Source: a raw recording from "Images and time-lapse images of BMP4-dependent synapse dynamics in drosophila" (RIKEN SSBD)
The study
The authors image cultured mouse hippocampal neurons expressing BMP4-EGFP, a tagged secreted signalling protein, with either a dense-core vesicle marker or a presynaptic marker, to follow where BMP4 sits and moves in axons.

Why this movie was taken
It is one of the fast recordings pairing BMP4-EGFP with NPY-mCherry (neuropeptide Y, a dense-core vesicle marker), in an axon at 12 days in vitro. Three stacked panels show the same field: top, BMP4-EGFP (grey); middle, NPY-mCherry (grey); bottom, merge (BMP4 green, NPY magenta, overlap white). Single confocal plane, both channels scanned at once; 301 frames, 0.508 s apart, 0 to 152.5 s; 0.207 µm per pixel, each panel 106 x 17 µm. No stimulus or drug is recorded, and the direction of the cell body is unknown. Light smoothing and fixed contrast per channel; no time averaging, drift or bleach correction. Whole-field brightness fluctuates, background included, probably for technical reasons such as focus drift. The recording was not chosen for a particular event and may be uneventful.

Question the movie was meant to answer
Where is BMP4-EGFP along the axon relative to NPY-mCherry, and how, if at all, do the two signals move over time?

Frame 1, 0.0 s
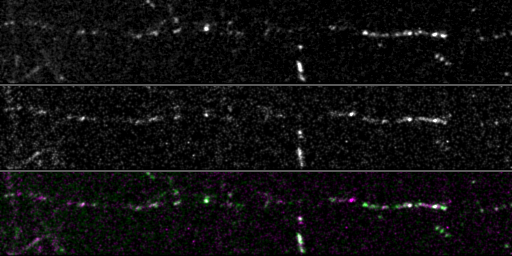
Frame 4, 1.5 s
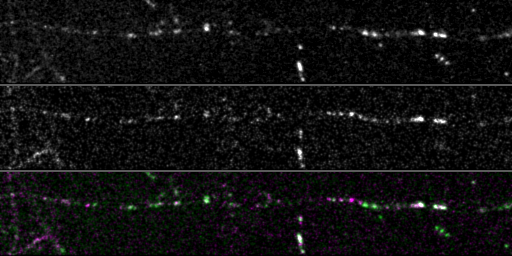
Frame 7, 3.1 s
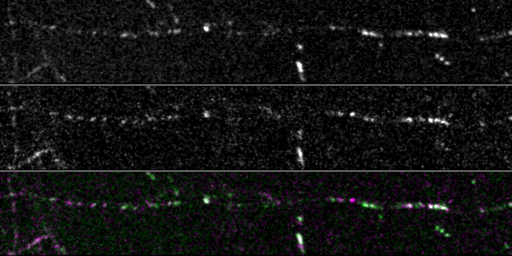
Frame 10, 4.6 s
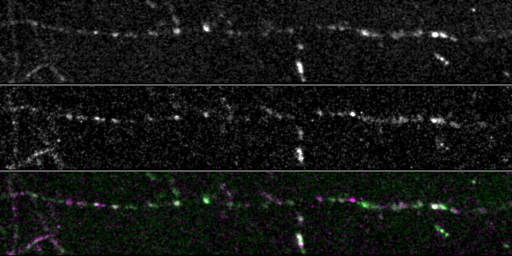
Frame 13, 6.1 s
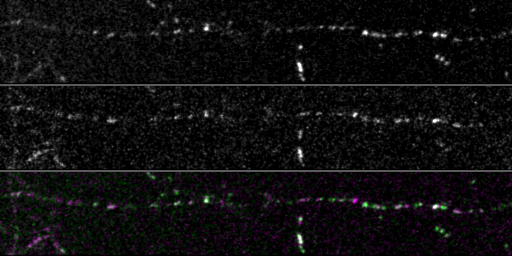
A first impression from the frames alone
The two traffic directions differ in speed and cargo ratio. Seen, from earlier measurements: carriers heading toward the far-end deposits typically move at 1.2-1.4 µm/s. Those coming back move at about 2-2.6 µm/s and are relatively richer in BMP4. Inference: the streams may use different motors or organelles, for example dense-core vesicles one way and endolysosomes the other. Overlapping axons of opposite polarity or pH-dependent EGFP brightness could also contribute.

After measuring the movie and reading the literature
Two-way axon traffic differs in speed and cargo
In one cultured mouse axon, 71 of 87 left-moving carrier tracks were faster than the typical right-moving one and most held less of the marker NPY relative to BMP4, but this movie cannot tell which direction leads to the cell body or which organelles these are.

The observation holds in this one axon; its cause is untested. Axon polarity, organelle markers, tag swap and pH neutralisation, which the interpretation needs, are all missing, and no second fast recording exists.

Two streams run along the axon. Correlating frames without picking particles gives BMP4 moving right at about 1.0 µm/s and left at 2.2-2.5 µm/s, while NPY is mostly in the rightward stream. Segment medians are 1.35 and 2.17 µm/s. By tracks, 71 of 87 left-movers beat the right median; the spreads overlap, with 25 of 89 right tracks above 2 µm/s.

Cargo also differs: 68 of 87 left tracks have a higher BMP4 share than the right median. The cause is mostly less NPY leftward, not clearly more BMP4. Speed alone does not explain it, since 25 fast right tracks average 0.36 and 52 fast left tracks 0.54.

Several measurements weaken the cargo claim. Choosing carriers by NPY shrinks the gap and removes its significance in fast-matched segments and well-linked tracks, as expected if NPY-poor carriers are what differs, but also a warning about selection. The brightest carriers show neither difference. The gap is not significant in the first 48 s, and slow carriers are alike. The sign is firmer than the size.

Could the processing have made this? The movie is a single plane, unaveraged, lightly smoothed and clipped by a fixed contrast. These act alike in both directions; injected equal-ratio carriers show no directional ratio bias, although faint leftward ones are missed slightly more often. Clipping may exaggerate low NPY. A single plane cannot exclude two stacked axons; laterally the streams coincide to within about 60 nm.

My preferred reading is that leftward is outward: published outward and return speeds for NPY and Golgi-derived vesicles resemble this pair, and EGFP-poor returning carriers would fit acidification. Low NPY leftward is not explained by that. The first reader's example, endolysosomes returning in the BMP4-rich stream, is less likely because EGFP fades in acid, but retrograde signalling endosomes remain possible. Two culture studies saw little directional speed difference.

The nearest paper opened, PMC9718525, already shows direction-dependent speed. What is left as new is a direction-dependent BMP4/NPY ratio in one axon. The source paper could not be read.

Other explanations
1. Leftward is retrograde: fast BMP4-rich signalling endosomes or endolysosomes (about 30%, the first reader's example). For: HcT/neurotrophin endosomes run at 2.5-2.8 µm/s retrograde in sciatic motor axons. Against: cultured hippocampal LAMP1/RAB7 retrograde values are 0.75-1.5 µm/s; EGFP should fade before mCherry in acid organelles; 59 of 87 left tracks hold both signals. Test: polarity plus LAMP1/RAB7; not possible here.

2. Two bundled axons of opposite polarity or expression (about 15%). Against: left and right carriers differ by 0.07 px in transverse position overall and in any 64-px bin by about 0.2 px, none significant (lowest p=0.08; fast-left alone up to 0.27 px, 56 nm, from few segments). Not excluded: processes stacked in z or closer than about 60 nm. Reversing carriers would argue for one axon, but the 11 candidates are not reliable.

3. Detection or display artefact as the main cause (about 5%). Against: detection-free correlation, shuffle null, injection with no directional ratio bias, four of five brightness bins. For: no ratio gap in the brightest bin and weaker gap with NPY selection, so its size is uncertain.

4. Different motors or adaptors on otherwise identical vesicles (about 5% as sole cause): explains speed, not ratio.

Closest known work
Nearest: PMC9718525 (opened in part). NPY, LAMP1 and RAB7 organelles all move faster anterograde than retrograde (NPY 1.52/1.07; Knabbe NPY 2.14/1.4 in its table). Same: directional speed difference of comparable size. Differs: in vivo thalamocortical axons, known direction, no BMP4, no two-cargo ratio. Left as new: only the BMP4/NPY ratio differing with direction, in one axon.
PMC3407799 (opened in part): Golgi-derived vesicles in cultured hippocampal axons 2.1 vs 1.6 µm/s; single colour.
PMC6128875 (opened in part): BDNF-mCherry in mature cortical axons 4.46 anterograde vs 2.05 µm/s retrograde; single colour.
PMC1180452 (opened in part): BDNF-GFP, no marked directional speed difference; contrary.
PMC7447270 (opened in part): hippocampal dense-core vesicles about 1 µm/s in both directions; contrary.
PMC5132087 (opened in part): independently moving cargo classes by two-colour imaging in SCG axons; other cargoes.
PMC13202839 (opened in part): dense-core vesicles circulate both ways in fly neurons; no ratio found in the passages read.

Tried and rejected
- Threshold-crossing slope spectrum: too broad to separate the streams.
- Low detection thresholds: as many hits in shuffled as in real frames.
- Direction-specific positivity thresholds, replaced by common ones.
- Reversals as proof of one axon: too ambiguous.
- Second movie as replicate: too slow.
- The earlier statement that the ratio gap nearly vanishes in the right third: true for segments, not for tracks.
- Neurites crossing the main axon: not measured.

